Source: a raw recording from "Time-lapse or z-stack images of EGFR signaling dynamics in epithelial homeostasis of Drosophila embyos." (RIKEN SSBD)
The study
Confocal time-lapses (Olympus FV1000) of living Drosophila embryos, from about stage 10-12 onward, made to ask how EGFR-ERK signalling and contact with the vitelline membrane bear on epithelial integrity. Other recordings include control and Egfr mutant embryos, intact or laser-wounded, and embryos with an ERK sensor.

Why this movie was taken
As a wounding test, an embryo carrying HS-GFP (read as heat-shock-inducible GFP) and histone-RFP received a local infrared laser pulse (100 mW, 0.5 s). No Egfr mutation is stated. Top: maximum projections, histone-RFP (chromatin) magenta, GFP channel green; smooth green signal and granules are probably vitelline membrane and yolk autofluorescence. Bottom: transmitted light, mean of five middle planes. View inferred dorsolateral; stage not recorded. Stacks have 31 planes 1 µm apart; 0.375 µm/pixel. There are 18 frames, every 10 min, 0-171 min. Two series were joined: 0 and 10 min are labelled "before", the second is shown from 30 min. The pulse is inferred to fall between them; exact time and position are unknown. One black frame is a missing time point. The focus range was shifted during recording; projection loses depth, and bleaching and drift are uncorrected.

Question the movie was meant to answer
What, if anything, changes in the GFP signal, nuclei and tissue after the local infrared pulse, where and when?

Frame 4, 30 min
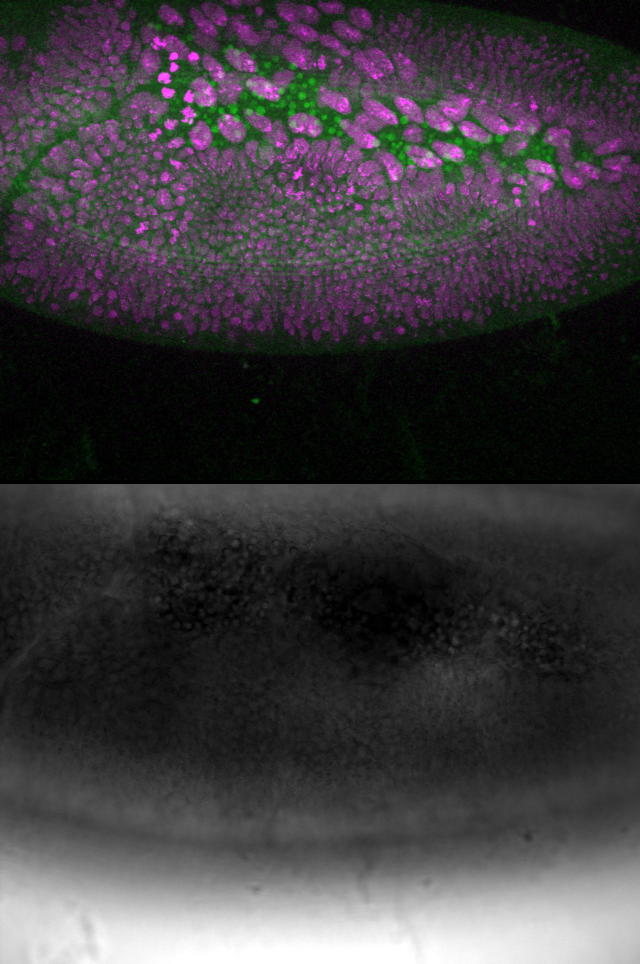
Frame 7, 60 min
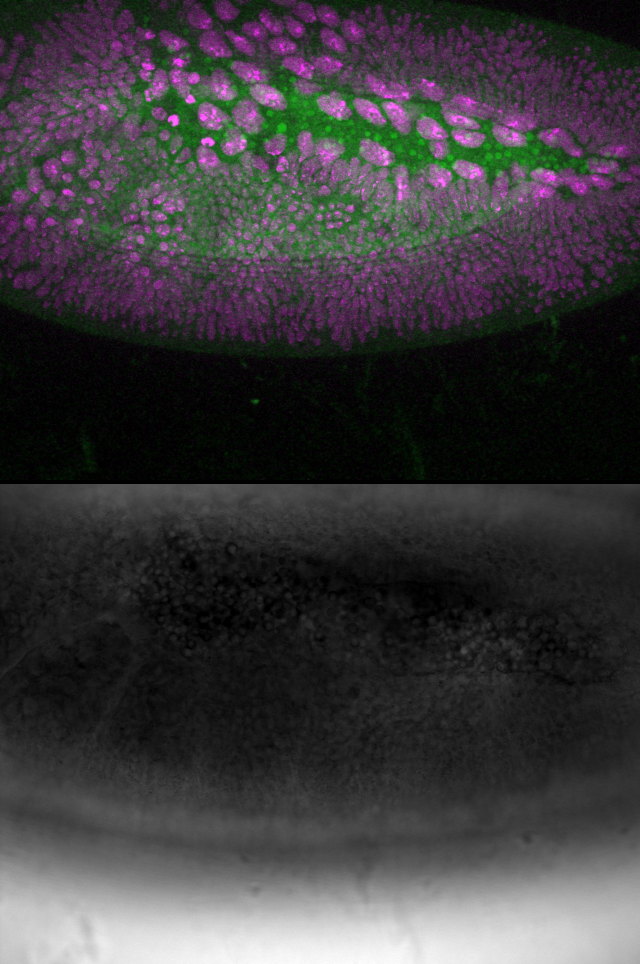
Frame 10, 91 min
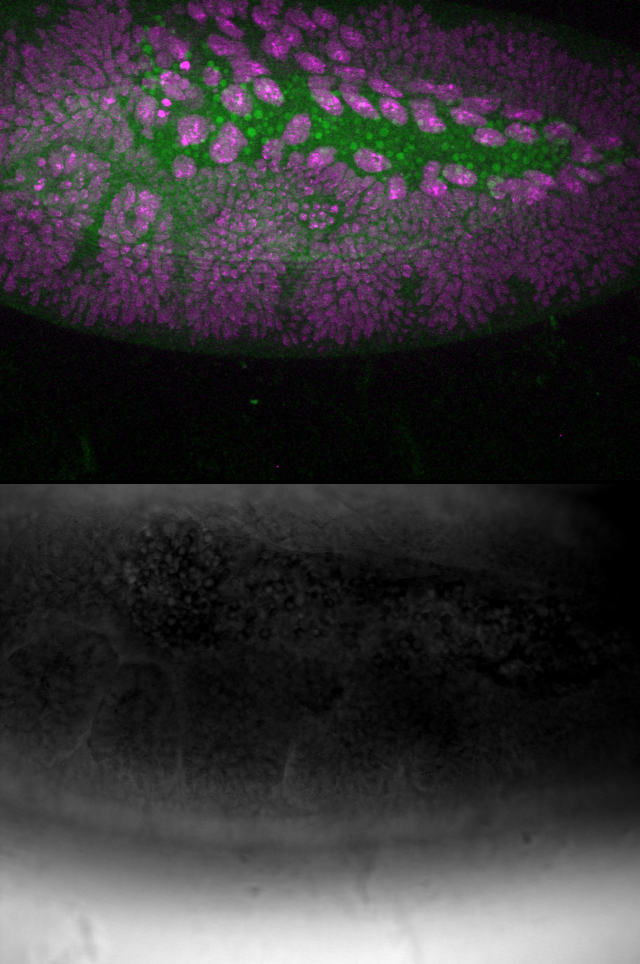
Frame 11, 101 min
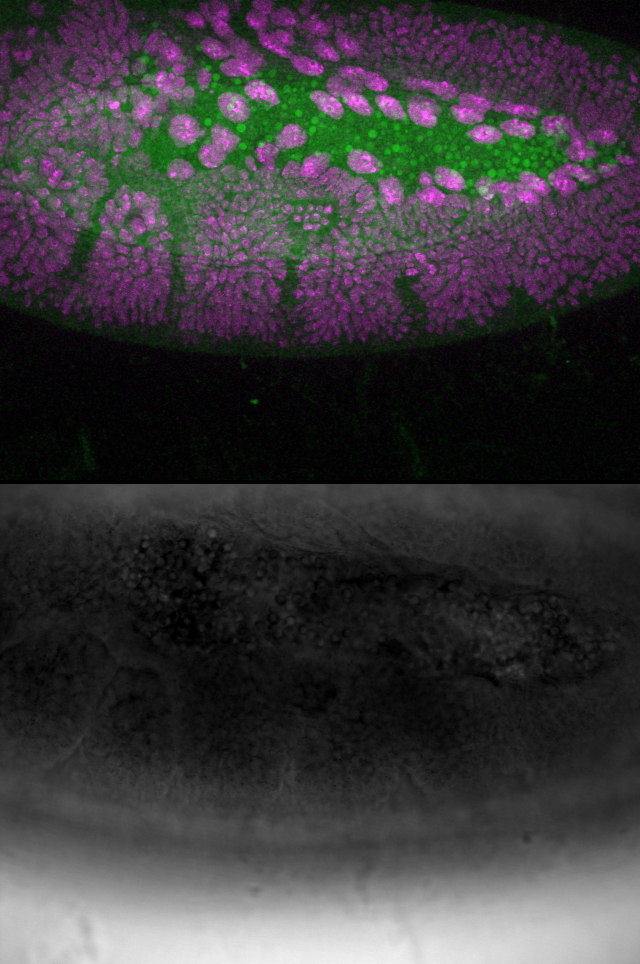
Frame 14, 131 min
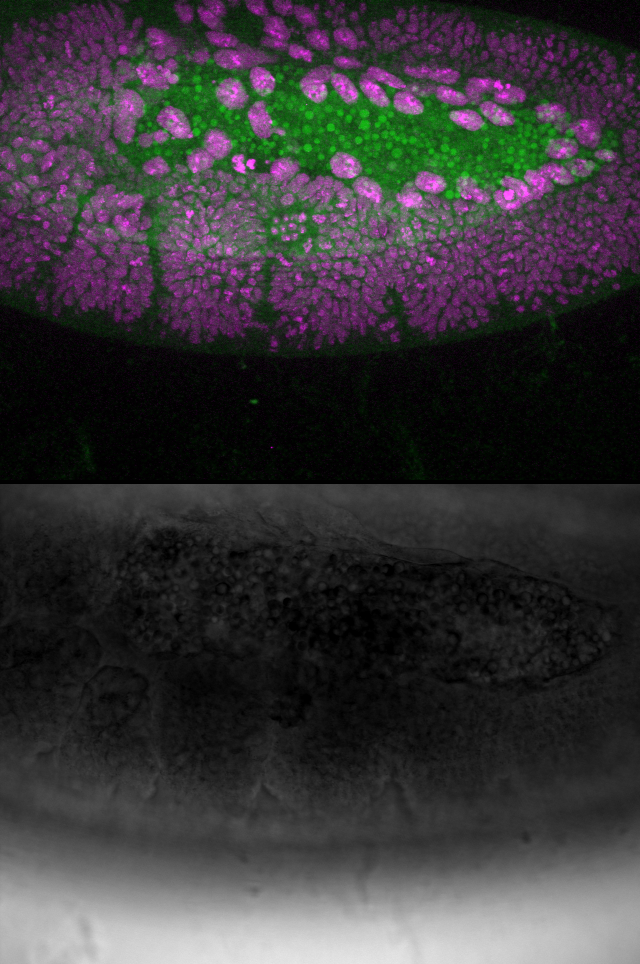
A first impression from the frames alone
A lattice of nuclei stays intact for about 100 min, as if fixed in place rather than dying by apoptosis. Seen: about ten small rounded nuclei keep their rows from 30 to 131 min while surrounding cells divide and fold. They keep histone-RFP and do not visibly fragment, apart from one compact bright nucleus at a corner. Established: apoptotic nuclei usually condense and break up, and are cleared. Inference: the pulse may have heat-coagulated these cells, leaving an inert tile that living epithelium carries along. Living but arrested cells would look similar. The pulse position is not recorded.

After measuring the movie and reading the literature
Laser-wounded cells persist as a rigid plug
In one living fly embryo, ten nuclei at what is probably the infrared laser wound kept the same relative positions for at least 90 minutes while neighbouring cells rearranged, as might be expected if the heat had fixed the cells in place, although whether they were dead was not tested.

Limits first: this is one patch in one embryo. There is no recorded pulse position, unpulsed movie, viability marker or 3D stack, so that the cells are dead, and that heat fixed them, are inferences.

The observation is sound. Ten small nuclei beside the amnioserosa keep their arrangement from 30 to 121 min, 10 of 10, within about 1 px (0.4 um) after rigid alignment. In a fairer control made after a first, too lenient one, the tile returns 10 of 10 nuclei between 60 and 121 min and 0 of 173 neighbouring groups do (maximum 8). The chromatin pattern of each nucleus also persists over that hour (median correlation 0.88 against 0.73 for swapped partners). At 131 min nine resolved nuclei still fit, by hand.

Several results go against a stronger claim. Of 14 unselected nuclei in the area at 30 min, only nine stay in register to 121 min, so the held group is smaller than the neighbourhood. Patch correlation fails to beat its 95th percentile at 30->91 and 121->131 min. Whether the pattern existed before the pulse is unclear: 8 of 10 points match from 60 back to 10 min, though only 6 of 10, at chance, from 30 min. Register is lost by 141 min. Transmitted light darkens over the tile (inside/outside 1.09 at 30 min, 0.38 at 141 min) but not steadily (0.80 at 131, 0.73 at 171 min).

A nucleus-poor ring forms round the tile, and the late nuclei look like bars whose axis turns; a tipping block is one reading.

Could processing have made it? Maximum projection hides depth, so overlapping nuclei, tilt and the late bars are ambiguous, and the transmitted panel averages five planes, so focus shifts alter darkness. Smoothing may raise texture correlations. The joined series leaves 10-30 min unobserved. None of these makes ten nuclei move 35 um together while their neighbours rearrange.

The source paper says such pulses were set to cause local wounds, and its Fig. 6A,B caption suggests this recording. Nearest opened work, PMC4846315, made cauterised patches tethered to the vitelline membrane; PMC7005178 says cauterisation elsewhere does not tether. A mobile cauterised block is thus expected. What is left is a measured example, and a caution that retained histone-RFP is not proof of life.

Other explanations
1) Ordinary necrosis in a plug held by neighbours or by a contracting wound edge, without heat fixation (about 0.25): fits late darkening and retention; near-1 px rigidity and unchanged chromatin texture favour fixation but do not exclude it. 2) Living but arrested cells (about 0.1): fits round nuclei and stable RFP; against are the dark disc, nucleus-poor ring and one compact bright nucleus. Lack of mitosis is weak evidence: same-size discs hold on average only 0.0-0.2 bright bodies until 131 min. 3) Normal structure such as a tracheal placode or pit (about 0.05): no similar rigid lattice was seen in neighbouring segments and 0 of 173 control groups behave so, but no unpulsed embryo was available. 4) Apoptosis of the tile: condensed bodies are visible near the amnioserosa, so it could be seen; only one corner nucleus looks condensed, and it persists. 5) Artefact: see full report; a frozen image is excluded by the 35 um motion.

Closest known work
Nearest opened: PMC4846315 (passages): femtosecond infrared laser cauterises Drosophila embryo tissue and can fix cells to the vitelline membrane as immobile boundaries. Same: heat-treated cells as an inert patch. Differs: other laser, and this patch moves 35 um. PMC7005178 (passages): boundaries become immobile only when made at the epithelium-vitelline interface; cauterisation per se does not immobilise, so a mobile block is expected. PMC10108703 (passages): source, same wound method; durable nuclear lattice not in passages read. PMC4832058 (passages): same group's infrared laser at 60 mW, 1 s, relaxes single tracheal cells; no persistence of nuclei. PMC1664555 (passages): laser heat shock in butterfly pupal wing can damage and kill cells. Not found in the open collection and not read: Miao and Hayashi 2015, a likely place for an earlier description. Left as new: only the measured nucleus-by-nucleus persistence of one mobile wound patch for 91 min.

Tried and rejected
First tracking control was too easy to beat because of noise peaks; replaced by a check. Automatic tracking lost one nucleus at 131 min (residual 19.8 px); hand picking gave nine. Patch correlation 30->91 min (0.65) did not beat the controls' 95th percentile (0.70), nor did 121->131 min. Clean absence of the pattern before the pulse: not established, as 60->10 min matches 8 of 10 points; this could be chance, or cells caught nearly where they stood. Local heat-shock GFP: tile, ring and outside differ by at most about 12 grey levels and follow whole-frame swings, but no positive example exists, so uninformative. Transmitted minima in frames 1-2 lie at the yolk edge and were ignored. Tipping: inferred from orientation only; overlapping columns or true elongation would look alike.

